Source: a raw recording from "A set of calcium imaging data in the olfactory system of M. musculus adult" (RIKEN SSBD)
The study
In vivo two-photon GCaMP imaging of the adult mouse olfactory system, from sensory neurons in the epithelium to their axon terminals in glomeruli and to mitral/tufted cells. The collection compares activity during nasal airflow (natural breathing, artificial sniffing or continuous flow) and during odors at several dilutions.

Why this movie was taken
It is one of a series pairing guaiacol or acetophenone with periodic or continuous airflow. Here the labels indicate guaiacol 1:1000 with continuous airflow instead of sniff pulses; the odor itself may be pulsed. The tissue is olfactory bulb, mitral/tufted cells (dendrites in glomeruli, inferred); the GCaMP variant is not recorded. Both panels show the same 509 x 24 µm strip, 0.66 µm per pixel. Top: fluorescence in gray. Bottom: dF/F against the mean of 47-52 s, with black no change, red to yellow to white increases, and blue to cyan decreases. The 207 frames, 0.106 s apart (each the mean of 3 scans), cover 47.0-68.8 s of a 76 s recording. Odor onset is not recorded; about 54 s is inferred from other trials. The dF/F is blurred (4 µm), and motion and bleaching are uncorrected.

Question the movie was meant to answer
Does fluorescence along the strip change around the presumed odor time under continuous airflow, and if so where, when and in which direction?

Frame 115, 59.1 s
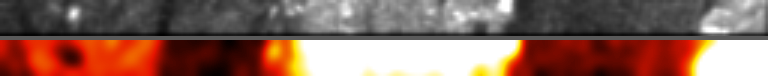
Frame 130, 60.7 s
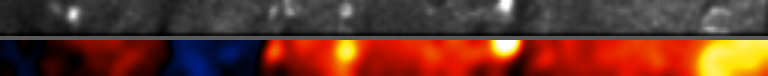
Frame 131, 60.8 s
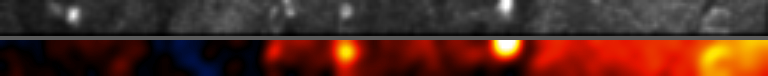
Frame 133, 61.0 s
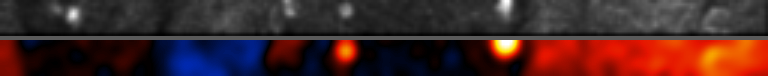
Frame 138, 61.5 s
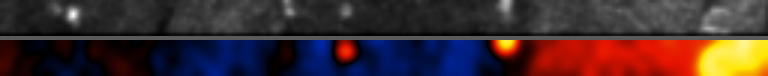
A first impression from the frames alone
Far-end region rises once more, off the beat, while its former partner is silent and below baseline. The far-end dF/F is weakening at 61.0 s, nearly saturates again at 61.3 s and has fallen by 61.9 s. The in-between neuropil, locked to it for ten pulses, dips at the same time. The rise comes about 1.1 s after the last joint burst, and the notes report it in a repeat trial. Possible causes are an odor-offset response, a flow change at switch-off, lingering odor carried by the next breath, or rebound. The split suggests that the two units follow different features of one stimulus, perhaps odor in one and flow in the other (inference).

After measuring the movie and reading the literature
One late glomerular flare after guaiacol pulses stop
After a train of guaiacol pulses, one patch in the mouse smell centre brightened once more at about half strength and off the beat while its neighbour only faded, in two of two guaiacol trials and none of two with another odor; leftover odor carried by a change in airflow is the likeliest cause, but it was not tested.

The cause of this event could not be tested: no valve, flow or breathing trace comes with the data, train length was not varied, and no clean-air switch-off was filmed.

What is seen is solid but small in number. After ten guaiacol pulses the far-end region brightens again. In movie 45 its dF/F falls to 0.90, climbs to 2.58 at 61.27 s and sinks. The rise is 54% of a pulse here and 49% in trial 46, five to six times the largest quiet-period excursion. It peaks 0.95 s after the last far-end peak in both trials, off the 0.61 s beat. The in-between neuropil, driven by the same pulses, shows no rise in either trial and sinks below baseline. It is present in 2 of 2 guaiacol trials and 0 of 2 acetophenone trials with the same flow label. Raw gray and colour panels agree; focus, clipping and repeated frames do not explain it, and averaging three scans samples each cycle six times. The strip edge cuts the region, so its full extent is unknown.

The likeliest cause (inference, about 55%) is guaiacol that lingers and is delivered once more by a flow change when the train ends. The far end keeps a tail for seconds after guaiacol but not after acetophenone, and under periodic flow it gives enlarged, shrinking responses to post-odor sniffs after guaiacol (one trial) but not after acetophenone (one trial).

Several measurements go against this. The first post-odor sniff is weaker than the second (0.062 against 0.200), and sniff responses fall to pre-odor size, then grow to 0.117 near 68 s. Washout explains neither. The far end also responded more strongly to guaiacol, so rebound could be odor-specific too. Offset or rebound excitation therefore keeps about 28%. Against a general rebound, the in-between neuropil in guaiacol and the right region in acetophenone pulsed as strongly without a late rise (0 of 4 region-trials). The rise is not strictly single: smaller later peaks follow.

The odor-versus-flow split is half supported. Before odor, periodic flow moves the in-between neuropil more than the far end (0.197 against 0.046). Yet its silence is weak evidence, because in trial 48 it misses a sniff that three other regions register. It is suppressed then.

The nearest paper opened, PMC13066794, reports OFF activity in the same kind of dendrites. What remains new is a late rise in a pulse-driven region, seen in two trials of one strip.

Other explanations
1. Odor-offset or rebound excitation in the bulb or its input (about 28%). For: fixed delay in 2 of 2; guaiacol only; weak-then-strong post-odor sniffs and late regrowth in movie 48; OFF responses are published. Against: the rise is in a strongly excited region with the pulses' spatial profile, whereas published ON and OFF ensembles are nearly mutually exclusive. Other strongly pulsed regions show none: in-between neuropil in 0 of 2 guaiacol trials, right1 (pulses 0.32-0.33) in 0 of 2 acetophenone trials, so rebound would not be general. Train length was not varied.

2. Release from lateral inhibition when the in-between neuropil falls silent (about 9%). For: in acetophenone trials that neuropil is already suppressed, and there is no rise. Against: it fell with every pulse without producing a rise; no manipulation.

3. The animal's own breathing or spontaneous activity (about 4%). For: irregular later small peaks in the far end. Against: same delay in 2 of 2; 5-6 times larger than quiet-period excursions.

4. Flow change alone, without odor (about 2%). Against: 0 of 2 acetophenone/continuous trials.

5. Motion, focus, saturation, splice or processing (about 2%). Against; raw 8-bit gray (67 to 111, 63 to 104) and the colour panel both show it. Averaging 3 scans per 0.106 s frame samples the 0.61 s cycle about six times, too finely for aliasing, and the 4 um blur cannot create a rise 130 um from another active region. Cropping leaves the far-end region cut by the strip edge, so its full extent is unknown, and the excerpt hides anything before 47 s. Unsubtracted offset affects dF/F sizes, not presence.

Odor-versus-flow split: partly supported, one trial. Before odor in movie 48 the in-between neuropil swings 0.197 and the far end 0.046. Counting against the inference from silence: in 48 the in-between neuropil misses the first post-odor sniff (no half-rise between 60.27 and 61.55 s) while left, right1 and far rise at 60.94-61.02 s. It is suppressed then, whatever feature it follows.

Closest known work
Nearest: PMC13066794 (opened in passages): mouse mitral/tufted glomerular dendrites, two-photon GCaMP6f, nearly mutually exclusive, anticorrelated ON and OFF ensembles after odor end; the panel includes acetophenone. Same: tissue, signal, post-odor activity. Differs: awake mice, 5 s odors, no pulsed artificial flow. Left as new: only that a pulse-driven region rises again about 0.9 s after the train while a co-driven neighbour undershoots, in 2 trials of one strip, possibly from leftover odor.

PMC3578271 (opened in passages): juxtaglomerular neurons and glomerular regions with OFF responses (2% of 91 responding glomerular regions); OFF latency in a cell tracked odor duration. Same: rise after offset. Differs: calcium dyes; duration was varied.

PMC8059884 (opened in passages): glutamate input to mitral/tufted dendrites can return slowly to baseline after odor offset, depending on glomerulus and odor. Same: odor-dependent tail. Differs: no discrete late rise in the passages read.

PMC8127944 (opened in passages): includes 1 s after a plume as response because of possible rebound in tufted cells. Differs: turbulent plumes.

PMC6597857 (opened in passages): inhalation-linked diversity of mitral/tufted cells; nothing on odor offset in the passages read.

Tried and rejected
- First bump statistics picked the second-to-last pulse in the guaiacol trials, so those late-rise values are wrong; redone with the last pulse fixed.
- A single resting rhythm that could pace the rise: baseline periodograms gave scattered peaks (0.4-2.5 Hz) with little power in any one.
- "A single late rise" as a strict claim: smaller later far-end peaks exceed baseline prominence in both guaiacol trials; dropped.
- Pure washout in movie 48: contradicted by the weak first sniff and the late regrowth to 0.117; probability lowered from 65% to 55%.
- Motion, focus, clipping, duplicate frames: none large enough found.
- Inner versus outer halves of the far region: both rise together.
- Ten searches found no readable source paper; PMC3027679 on nasal flow rate had no match for offset terms.

